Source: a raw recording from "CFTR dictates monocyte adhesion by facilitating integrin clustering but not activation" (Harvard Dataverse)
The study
The authors ask what part CFTR, the protein mutated in cystic fibrosis, plays in monocyte adhesion and in the behaviour of integrins. This assay records monocytes in a flow chamber on three experiment days, with or without the chemokine CCL2 and with 0, 10 or 50 µM CFTR inhibitor.

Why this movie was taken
It is one of several fields of the condition with CCL2 and no inhibitor (2022-09-14), for comparison with the other conditions. 'Rolling' names the assay file, not what each cell does. The monocyte source is not recorded here; other folders use human blood monocytes. The sheets label the run '5P10I10CCL2'; the paper describes a coating of P-selectin and ICAM-1. Greyscale is transmitted light with DIC-like relief; nothing is fluorescently labelled, so integrins cannot be seen. Dark bands at top and bottom appear to be channel walls. Flow is right to left (inferred). Scale is about 0.97 µm per pixel (inferred). Every third raw frame is shown: 200 frames, 0.3 s apart, 0 to 59.7 s, no registration. Shear stress and time since flow began are unknown; no addition during the movie is recorded. Cell density differs between fields.

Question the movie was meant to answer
How do monocytes behave on the chamber surface under flow with CCL2 and without CFTR inhibitor?

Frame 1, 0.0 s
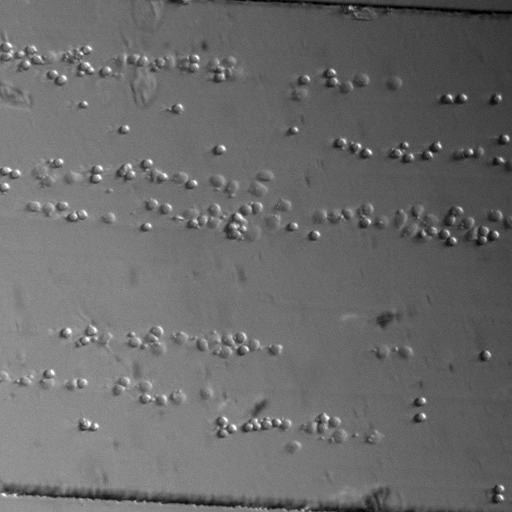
Monocytes are being carried through a flow chamber whose floor stands in for inflamed endothelium. From other work, PSGL-1 on the monocyte forms brief bonds with P-selectin, which slow the cell into rolling. CCL2 then signals through CCR2 to switch β2 integrins such as LFA-1 into a high-affinity state that grips ICAM-1, so the cell stops, and it may then spread and crawl. The run label suggests that CCL2 is coated alongside the two ligands, though this is not certain. With CFTR uninhibited, this field gives the baseline for asking whether CFTR supports that integrin step.

Many monocytes are already on or near the floor, so capture probably began before recording. Some are compact, bright-edged spheres, as expected of rolling or newly arrested cells; others are broader and low in relief, which suggests spreading over minutes, although a different focal height could look similar. Most cells sit in strings and clusters running roughly along the flow, with bare floor between them. Adherent monocytes may be catching passing ones, since leukocytes also carry PSGL-1 and L-selectin, or the ligand coating may be streaky. One frame cannot separate rolling from firm arrest; displacement in the coming seconds will.

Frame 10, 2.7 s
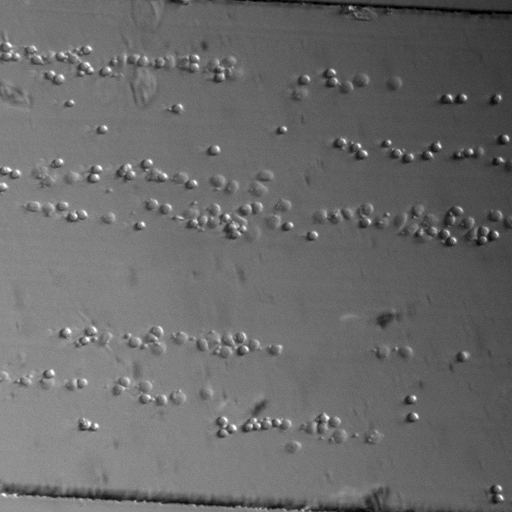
The field now separates into two states: most monocytes are holding still, while a minority roll downstream. Nearly all the low, broad cells and many spheres in the strings keep their places, consistent with firm adhesion, probably through β2 integrin on ICAM-1. Their stillness under flow weakens the idea that the flat-looking cells are merely drifting at another height.

The moving cells are mostly isolated, compact spheres, averaging roughly 1 to 8 µm/s. The motion can be jerky: one small sphere creeps and has almost stopped by 2.1 s, then lurches forward, and a faster neighbour surges to nearly 30 µm/s between 1.8 and 2.1 s before slowing. That fits P-selectin–PSGL-1 bonds forming and breaking in small, fluctuating numbers. One lone sphere stays put nearby, so arrest does not require a cluster.

Within strings, individual spheres also shift downstream past stationary cells, so some members remain only loosely held. No rolling cell clearly converts to lasting arrest here; under 3 s is too short to judge CCL2's effect.

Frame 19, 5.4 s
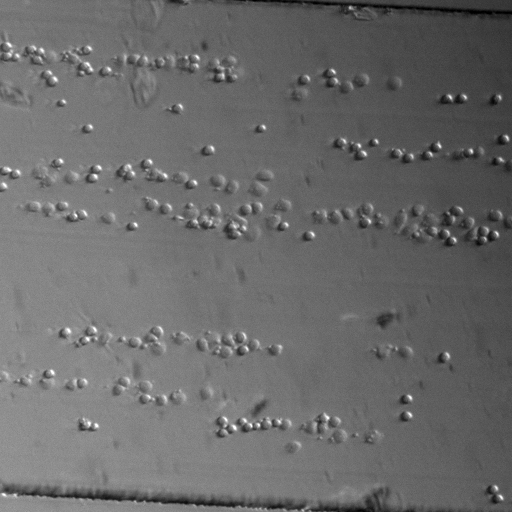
Rolling continues alongside firm adhesion, and the strings are now visibly gaining and holding cells. At the upstream end of an upper cluster, an extra sphere appears between 4.8 and 5.1 s, after a faint streak just upstream that is probably the same cell in free flow. A newcomer settling beside held cells supports capture by already adherent monocytes, though P-selectin beneath could also have caught it.

In the dense central string, a loose sphere travels about 15 µm downstream until 4.2 s, then nearly stops among its neighbours. Integrin activation by CCL2 could explain this, but so could contact with those cells or shelter from flow; about a second of slowing does not establish arrest.

Isolated rollers mostly average 1–8 µm/s, and one covers about 5 µm within 0.3 s near 4 s before slowing, again consistent with selectin-bond turnover. The broad cells and the lone arrested sphere stay put, so their adhesion has now withstood flow for over 5 s.

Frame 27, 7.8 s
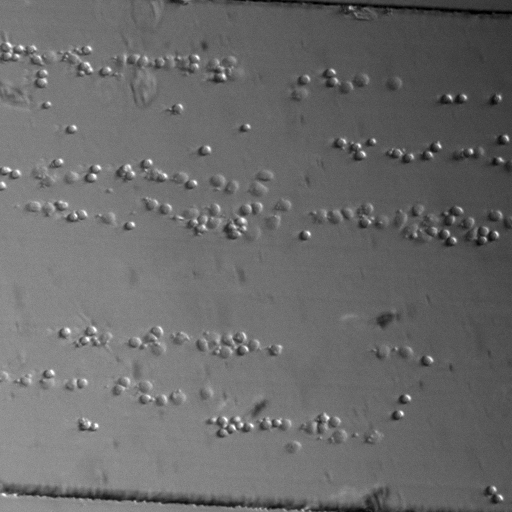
Selectin-type rolling persists, and neighbouring cells differ mainly in how well they are held. Two isolated spheres that began side by side across the flow separate, one moving about 2 µm and the other about 9 µm. They should feel similar shear, so differences in bond number, PSGL-1 or local coating probably explain the gap. Faster rollers average 6–7 µm/s, but at least one slows from roughly 11 to 3 µm/s over the interval. That could be new bonds forming, perhaps with early integrin engagement, but it is still moving, so this is not CCL2-triggered arrest.

Within the lower string, several spheres roll about 10 µm downstream and bunch behind held cells, so strings also grow denser by rearranging members they already have; one sphere lies clear of the string's downstream end by 7.8 s, so bunching can also shed a cell. In the upper cluster that gained a sphere, a cell on its upstream side shifts against its neighbours between 7.5 and 7.8 s; if this is the newcomer, its capture was only loose. The broad cells and the lone arrested sphere remain fixed.

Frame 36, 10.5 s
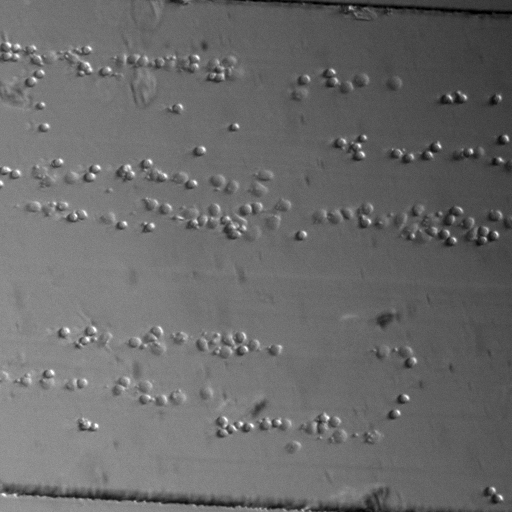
Strings now lose monocytes as well as gain them, and rolling shows abrupt slips. An irregular, sphere-bearing body at the downstream end of the central string creeps until 9.0 s, breaks away, covers about 32 µm by 9.6 s, then nearly stops on bare floor. Shear probably broke its last contacts, and re-tethering to P-selectin is the simplest brake. Integrin engagement is possible, but a pause of under a second cannot show CCL2-driven arrest.

An isolated roller barely moves until 9.0 s, edges forward, then jumps about 15 µm between 10.2 and 10.5 s, as if few bonds held it and they failed together; in neutrophils rolling on P-selectin, each breaking membrane tether releases such a jump (PMC4928115). Other isolated rollers average about 1–6 µm/s.

The lower string loses two members that had bunched there, gone by 8.7 s without re-tethering in view, while an extra sphere appears beside the dense central cluster by 10.5 s, probably a fresh capture. Bunching therefore does not guarantee retention. The broad cells and the lone arrested sphere remain fixed, so their hold is much stronger.

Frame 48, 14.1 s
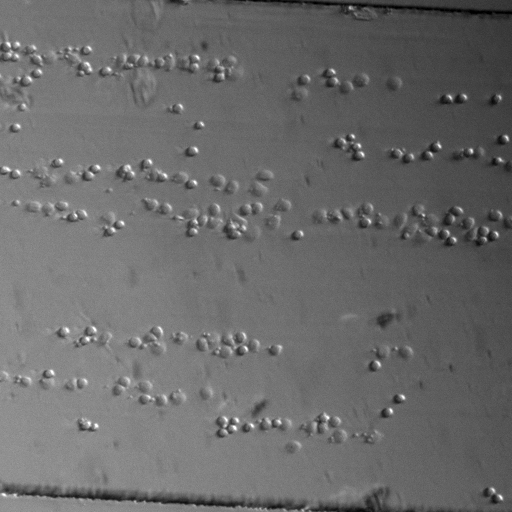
Shear keeps stripping loosely held monocytes from clusters, and several of them re-tether downstream, so strings partly exchange members. The irregular body that broke from the central string creeps until 11.7 s, surges about 27 µm by 12.3 s, then nearly stops beside a sphere and a broad cell. A sphere from the dense cluster, probably the one captured there by 10.5 s, likewise moves roughly 25 µm after 11.7 s and has held beneath a pair of cells since about 12.9 s. In the upper string, a cell leaves the downstream edge of the cluster nearest the inlet after 11.1 s, covers about 50 µm by 12.0 s, then slows stepwise along its neighbours. It is probably the sphere caught there at about 5 s, so a hold of some 6 s was still reversible. Braking beside held cells fits cell–cell tethering or local shelter; new integrin bonds are possible, but a second or two cannot establish CCL2-driven arrest.

Contact does not guarantee capture: another sphere rolls away from a broad cell and past a second at about 10 µm/s. Isolated rollers average about 1–10 µm/s, as renewing selectin bonds would allow. Broad cells stay fixed.

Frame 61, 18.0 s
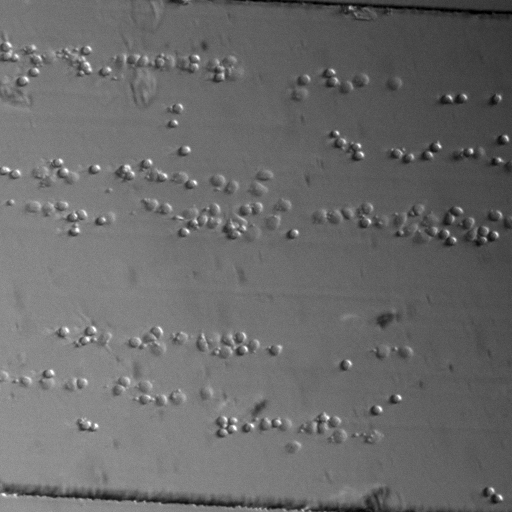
Re-tethering next to held monocytes proves temporary, which argues that these stops were selectin or cell–cell holds rather than arrest. The irregular body that had braked beside a broad cell creeps, then breaks away between 17.4 and 18.0 s and travels about 26 µm, now lying beneath another pair. Its neighbouring sphere slips about 13 µm in the same moment, while the broad cell stays put. The sphere that had seemed held since 12.9 s has crept about 8 µm, so it was still rolling.

In the string above, one member of a pair also jumps about 17 µm after 17.4 s. These coincident slips could suggest a flow pulse, but a nearby isolated roller continues at its usual 5–8 µm/s, favouring local bond failure or disturbance.

Another roller covers about 14 µm by 15.3 s, then slows to about 5 µm/s, without stopping. The broad cells and the lone arrested sphere have now resisted flow for 18 s, as expected of integrin-mediated adhesion.

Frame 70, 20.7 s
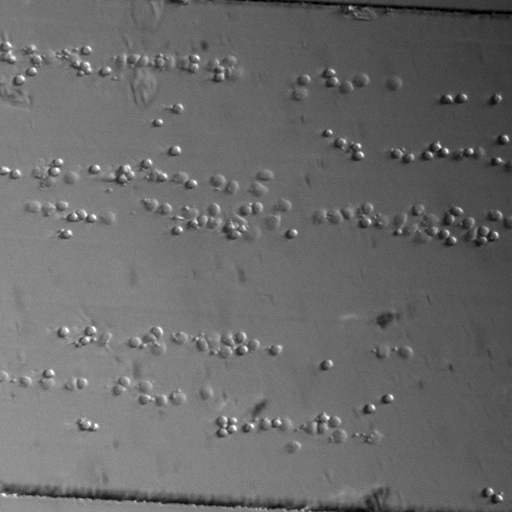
Monocyte capture and selectin-like rolling continue, and strings gain members faster than any visible arrest occurs. A cell absent at 18.6 s appears beneath the upper of the two central strings at 18.9 s, travels about 27 µm along it by 19.8 s, slows sharply, and is almost still under a compact cluster by 20.4 s. Braking on reaching held cells again fits leukocyte–leukocyte tethering or shelter from flow. CCL2-triggered integrin activation could also act this quickly, but so brief a pause cannot establish it. Farther upstream, another extra sphere lands at 20.1 s and rolls about 10 µm to lie beside a small group by 20.7 s, probably a second capture.

Two spheres next to broad cells creep up to about 8 µm downstream and close up against other spheres, so contact with a firmly held cell did not anchor them. The irregular body that surged earlier now creeps at about 3 µm/s, implying that bonds have re-formed. Isolated rollers average about 1–7 µm/s.

Held cells are changing too. At the downstream end of a small group near the upper wall, one held sphere has lost about a fifth of its relief since about 8 s while its neighbours stay sharp, so it is probably spreading. Broad cells and the lone arrested sphere stay fixed.

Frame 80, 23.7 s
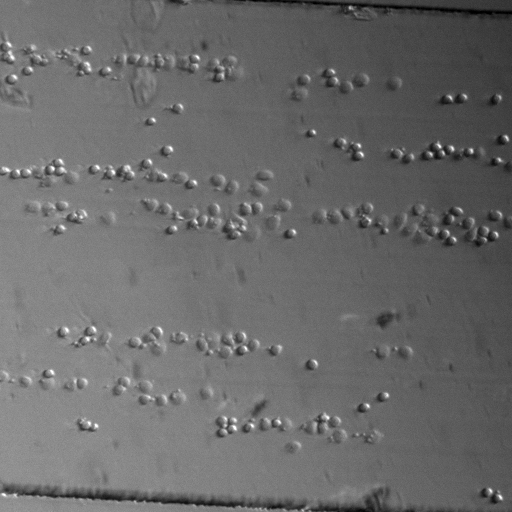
Braking beside held monocytes again proves reversible, which weakens CCL2-driven arrest as the explanation for the recent pauses. A sphere, possibly the one that had just stopped there, slips off the compact cluster in the upper central string after about 21.3 s. It travels roughly 26 µm by 22.2 s, slows beside a broad cell, and joins a pair farther downstream by 23.7 s. This stop-and-go passage fits P-selectin bonds or leukocyte–leukocyte tethers failing and re-forming. Another sphere, absent farther downstream at 20.7 s, appears by 21.0 s and then only creeps, so it was probably released upstream and re-tethered.

In the string below, the upstream member of a trio slips about 10 µm between 22.8 and 23.1 s and packs against the other two. Nearer the inlet, the newcomer at the small group nearly stops against its members by about 23 s, and a further sphere lands behind it at 22.8 s, so capture continues. Isolated rollers average about 1–5 µm/s, at the slow end of earlier values, but none clearly converts to firm arrest. The broad cells and lone arrested sphere stay fixed.

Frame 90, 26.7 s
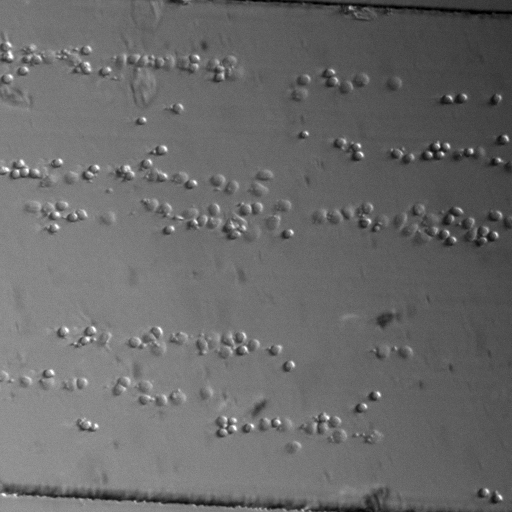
Shear breaks up a compact monocyte cluster, and the released cells dock on the next group downstream, so strings can grow by redistributing cells they already hold. In the upper central string, three clustered spheres shift against one another by 24.6 s. Between 25.8 and 26.7 s two break away, one covering about 27 µm and the other about 12 µm, and pack against a stationary trio while the third stays behind. Their near-simultaneous release suggests they shared load through mutual contacts or were dislodged together. Docking on held cells fits leukocyte–leukocyte tethering or shelter, but is too recent to call arrest.

In the string below, one sphere leaves its group after 24.3 s and creeps in stages to the broad cells, as expected when few bonds fail and re-form.

One isolated roller creeps at 2–3 µm/s until 24.9 s, then averages about 11 µm/s; most others average 1–3 µm/s. This slower rolling could reflect more selectin bonds or early integrin engagement, but the cells are still moving. Broad cells and the lone arrested sphere remain fixed.

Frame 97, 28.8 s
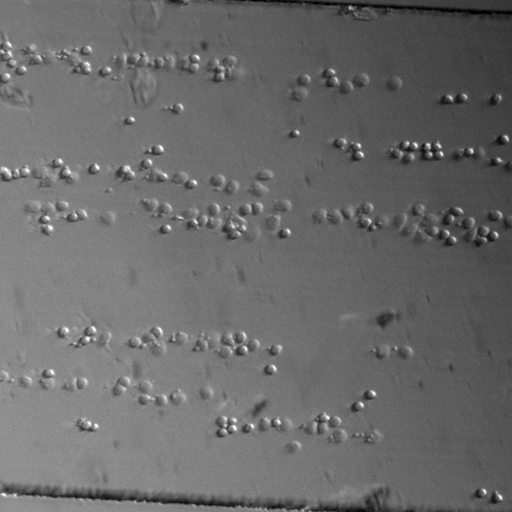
Docking on held monocytes again fails to anchor cells, and this time a whole group is loosened. At the downstream end of the upper central string, the packed spheres, probably including the recent arrivals, open from a cluster into a short line between 27.0 and 27.6 s and shift downstream, and some appear to leave the view. Added drag from newcomers could have pulled weakly held neighbours loose. Just upstream, one member of a pair separates, rolls about 20 µm in steps, and slows over a broad cell while its partner stays.

Farther upstream, the compact cluster has about two more spheres by 28.8 s, with neighbours still in place, so capture continues. Their source is unclear, but leukocyte tethering or P-selectin beneath could have braked them.

Isolated rollers average about 1–8 µm/s, a spread that differing selectin-bond numbers could produce. No roller visibly converts to lasting CCL2-driven arrest; broad cells and the lone arrested sphere stay fixed.

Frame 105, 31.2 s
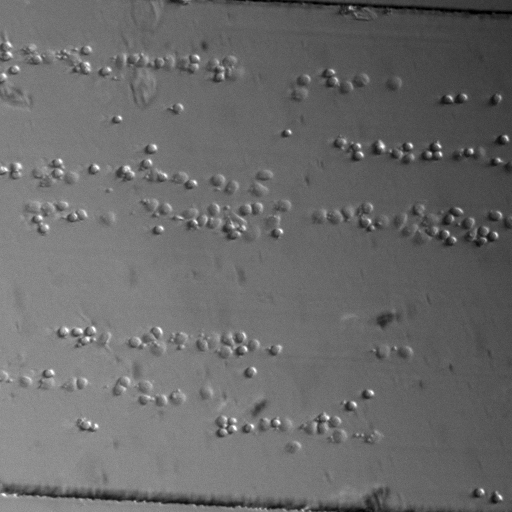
Recently captured monocytes are already coming loose, so joining the compact cluster in the upper central string did not anchor them. After 29.7 s the row of spheres along its upper edge opens up. One or possibly two overlapping spheres move about 25 µm into the gap downstream and are slow there by 30.9 s, while the cells beneath stay put. Breakage of weak P-selectin or cell–cell bonds, followed by re-tethering, explains this more simply than CCL2-driven arrest.

Farther downstream in the other strings, a sphere slides about 7 µm off a broad cell, which keeps its place, and a trio repacks. In the lower half, an extra sphere sits between held cells by 30.3 s, probably a new capture.

At least five widely separated rollers now move at about 3 µm/s, suggesting similar shear and bond density, though others span 1–8 µm/s. No roller clearly stops for good; broad cells and the lone arrested sphere hold past 31 s.

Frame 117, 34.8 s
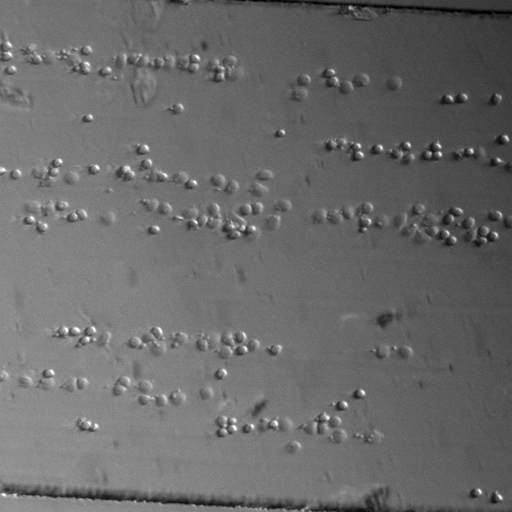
Bond failure still arrives in bursts, and released monocytes land on neighbours downstream. In the dense central string, a sphere beside a broad cell creeps only about 4 µm until 34.2 s, then slips roughly 20 µm by 34.8 s against a held cluster, leaving the broad cell in place. In the string above, the overlapping pair that had slowed in the gap separates; one sphere stays and its partner rolls on along the string to the downstream end.

An isolated roller crossing bare floor moves at about 3 µm/s until 32.4 s, surges to about 18 µm/s, then slows to 5–10 µm/s. With no neighbour to brake it, re-forming P-selectin bonds are the likely cause. Two spheres farther upstream that began side by side both average about 2 µm/s, as expected of similar shear and similar bond turnover. Others span 1–8 µm/s.

The clearest approach to arrest comes from the irregular body that broke from the central string at 9 s and has since rolled as a rounder sphere. Below the broad cells of the dense string's downstream end, its rolling falls from about 3 to 0.5 µm/s. More selectin bonds or integrin engagement could both do this. The lone sphere and broad cells remain fixed.

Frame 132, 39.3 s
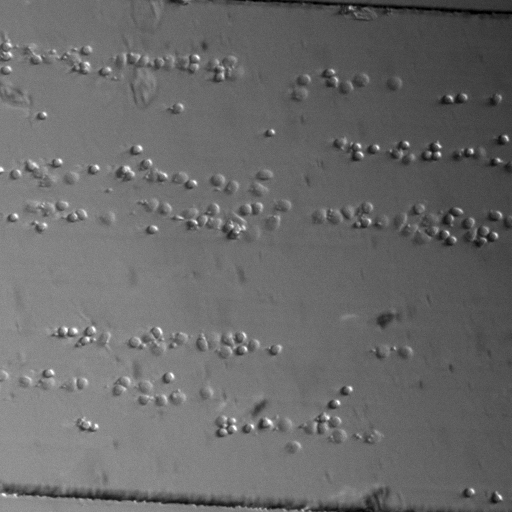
Monocyte rolling remains reversible, and one cell is lost from its string without visibly re-tethering. The sphere at the downstream tip of the string nearest the inlet creeps about 12 µm, then disappears between 36.9 and 37.2 s, with no new sphere seen on the floor just downstream. Its last bonds probably failed and returned it to free flow, while the neighbour behind it stays.

The sphere that recently reached the dense central cluster appears to pack into or over its members by 36.3 s and remains there. Leukocyte–leukocyte tethering fits, though 3 s does not establish integrin arrest. Farther downstream, a sphere creeps from its small group, then slips about 13 µm between 38.7 and 39.0 s.

Two isolated rollers cover 45–50 µm at about 10 and 11 µm/s without pausing, though both fluctuate as selectin bonds turn over. Others creep at 0.4–3 µm/s, so bond number or local coating probably differs severalfold. The former irregular body does not measurably move, resting on floor near broad cells but not clearly touching them; this is the first roller seen to stop for several seconds, as integrin engagement or a larger set of selectin bonds would allow. The lone sphere and broad cells hold past 39 s.

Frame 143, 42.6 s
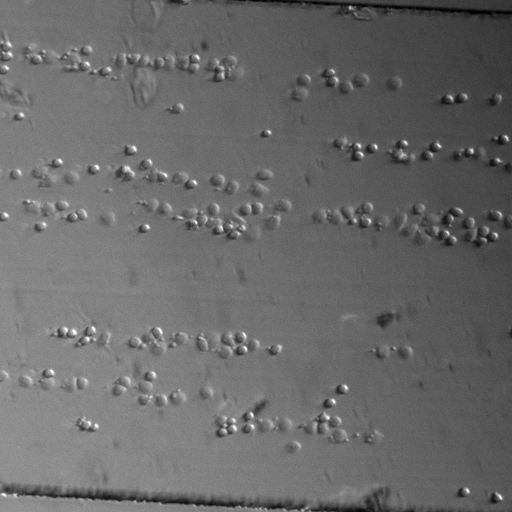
Holding against neighbours fails again, this time after longer dwells. Nearer the inlet, a trio loses one member after 40.2 s as the next group downstream gains one, a direct transfer of about 35 µm. The departing cell is probably the one that lodged there at about 23 s, so some 17 s of near-stillness was reversible. A sphere also slides about 13 µm to the downstream edge of the dense central cluster after 41.4 s, leaving the others in place; it may be the cell that docked there by 36.3 s. Such late releases favour P-selectin or leukocyte–leukocyte bonds, or integrin bonds too few to last, over stable arrest.

In the lowest string, a sphere rolls off a broad cell at about 9 µm/s until 40.5 s, then creeps at about 3 µm/s to lie beside another sphere. The broad cell does not move, so the two differ in grip on the floor.

Isolated rollers average 1–7 µm/s. One passes a broad cell at about 5 µm/s without being caught. The former irregular body still moves only about 0.3 µm/s; the lone sphere and broad cells hold past 42 s.

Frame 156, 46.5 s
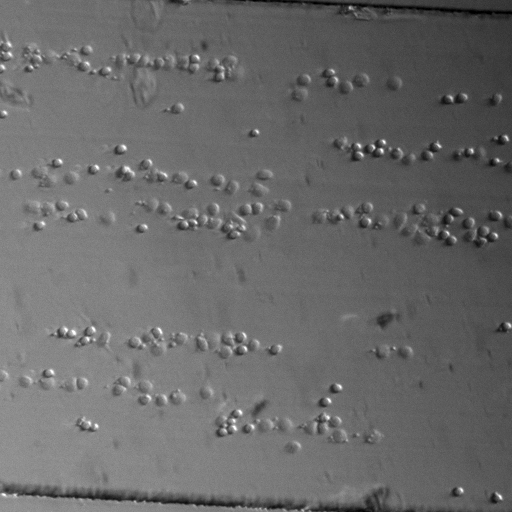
Monocytes again redistribute between groups, while a few cells come close to lasting arrest. In the upstream string nearest the inlet, two spheres leave the broad cells they rested against, cover about 15–20 µm between 42.9 and 45.3 s, and pack against a held trio while the broad cells stay. Their near-simultaneous release suggests shared load through mutual contact. At the dense central string, a sphere on the cluster's downstream edge, probably the one that had just slid there, slips about 25 µm after 43.8 s, slows among small spheres and works past them.

In the lower half, a sphere rolls off a broad cell, brakes beside the next pair by 43.8 s, and is gone by 44.4 s. Touching held cells slowed it only briefly, consistent with transient P-selectin or leukocyte–leukocyte tethers.

Isolated rollers now average about 0.5–3 µm/s. The former irregular body has crept only about 0.3 µm/s for over 10 s on floor near held cells, and the cell captured between held neighbours at about 30 s has moved only about 2 µm since 37 s. Integrin engagement could be holding both, though many selectin bonds or, for the second, its neighbours could do the same. The downstream-end sphere of the inlet-side string is also losing relief in place, probably spreading. The lone sphere and broad cells hold past 46 s.

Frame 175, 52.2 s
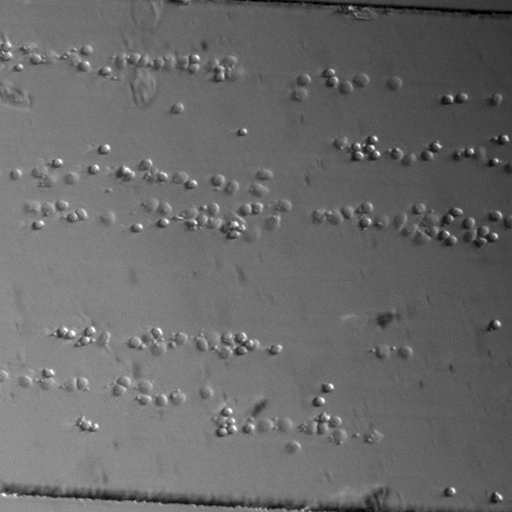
Monocyte rolling is slow, with most isolated rollers averaging about 1–3 µm/s. Cells followed since the start show no shared change in speed: one keeps about 2 µm/s, some have quickened and another has slowed. The field therefore looks calmer mainly because its fastest rollers have left, and neither falling shear nor a general rise in integrin binding is needed. One roller even speeds up from roughly 0.6 to 4 µm/s after 51 s while another holds near 3 µm/s.

A sphere from the dense central string starts at about 6 µm/s and slows progressively to about 2 µm/s after 20 µm, on bare floor without touching a neighbour. Growing bond number fits, and this is a plausible approach to CCL2-triggered arrest, but the cell still advances.

The lone arrested sphere, by contrast, keeps its place and flattens: its relief falls while nearby rollers and fixed marks stay sharp, as expected if integrin adhesion is maturing into spreading. In the upstream string, clustered spheres repack; in the lower half, an extra sphere lies among held cells by 52.2 s, probably a new capture. Near the lower wall, one sphere stays still while its neighbour rolls about 8 µm, so their grip differs under similar flow. Broad cells hold past 52 s.

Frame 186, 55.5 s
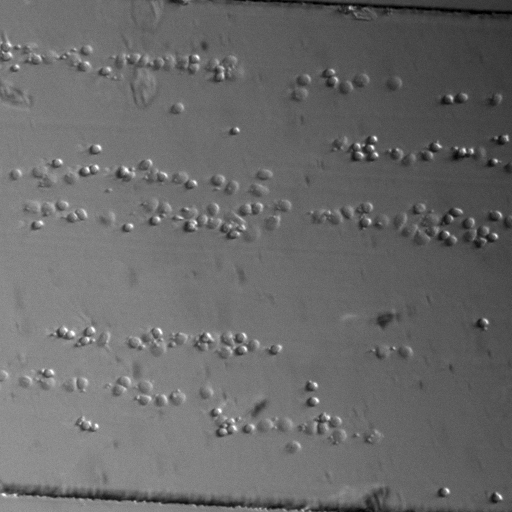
Monocytes keep rolling at a low, fairly uniform speed, and the slowing sphere downstream of the dense central string has not arrested. It is probably one of two spheres there; both advanced about 8–9 µm, so its slowing was reversible or incomplete. Two rollers farther across the flow also average about 2 µm/s, suggesting similar shear and selectin-bond density. Yet two neighbours in the lower half covered about 15 and 6 µm, so individual grip still differs. The former irregular body does not measurably move, after some 20 s of near-arrest on floor close to held cells.

Slips persist within strings. A sphere leaves the dense central cluster, creeps until 54.3 s, jumps about 20 µm by 54.9 s, then brakes against the next held cells. In the string below, the recently arrived sphere surges onto a broad cell, crosses it more slowly and reaches the next one, about 44 µm in all. Brief tethers to adherent cells fit this passage, though collision or shelter could also slow it. An extra sphere in an upstream group is probably a new capture. Broad cells and the lone arrested sphere hold past 55 s.

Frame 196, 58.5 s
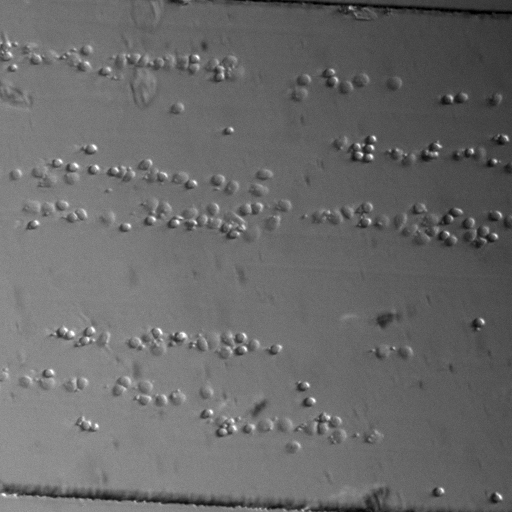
Monocytes still roll rather than arrest, and isolated rollers are slow and closely matched, mostly at about 1–3 µm/s. Similar shear with steady selectin-bond turnover explains this. Even the longest pause now fails: the former irregular body, almost motionless for about 24 s, resumes creeping after 57 s on floor near held cells. Its hold was therefore reversible, whether it rested on selectin bonds or on a few integrin bonds.

Flow still moves cells quickly once bonds fail. In the lower half, a sphere slips about 8 µm off its cluster between 56.1 and 56.4 s, then slows to about 6 µm/s and reaches the broad cell downstream, consistent with brief tethering or shelter. In the dense central string, another rolls about 15 µm off its neighbours more evenly. In the string above, one of a touching pair moves about 12 µm, slowing from roughly 9 to 2 µm/s, while its partner stays, so grip differs even between adjacent cells.

The lone sphere and broad cells have held for over 58 s. Firm adhesion and rolling therefore coexist with CCL2 and uninhibited CFTR; the cell captured at about 30 s still holds between its neighbours, but no free roller has stopped for good.

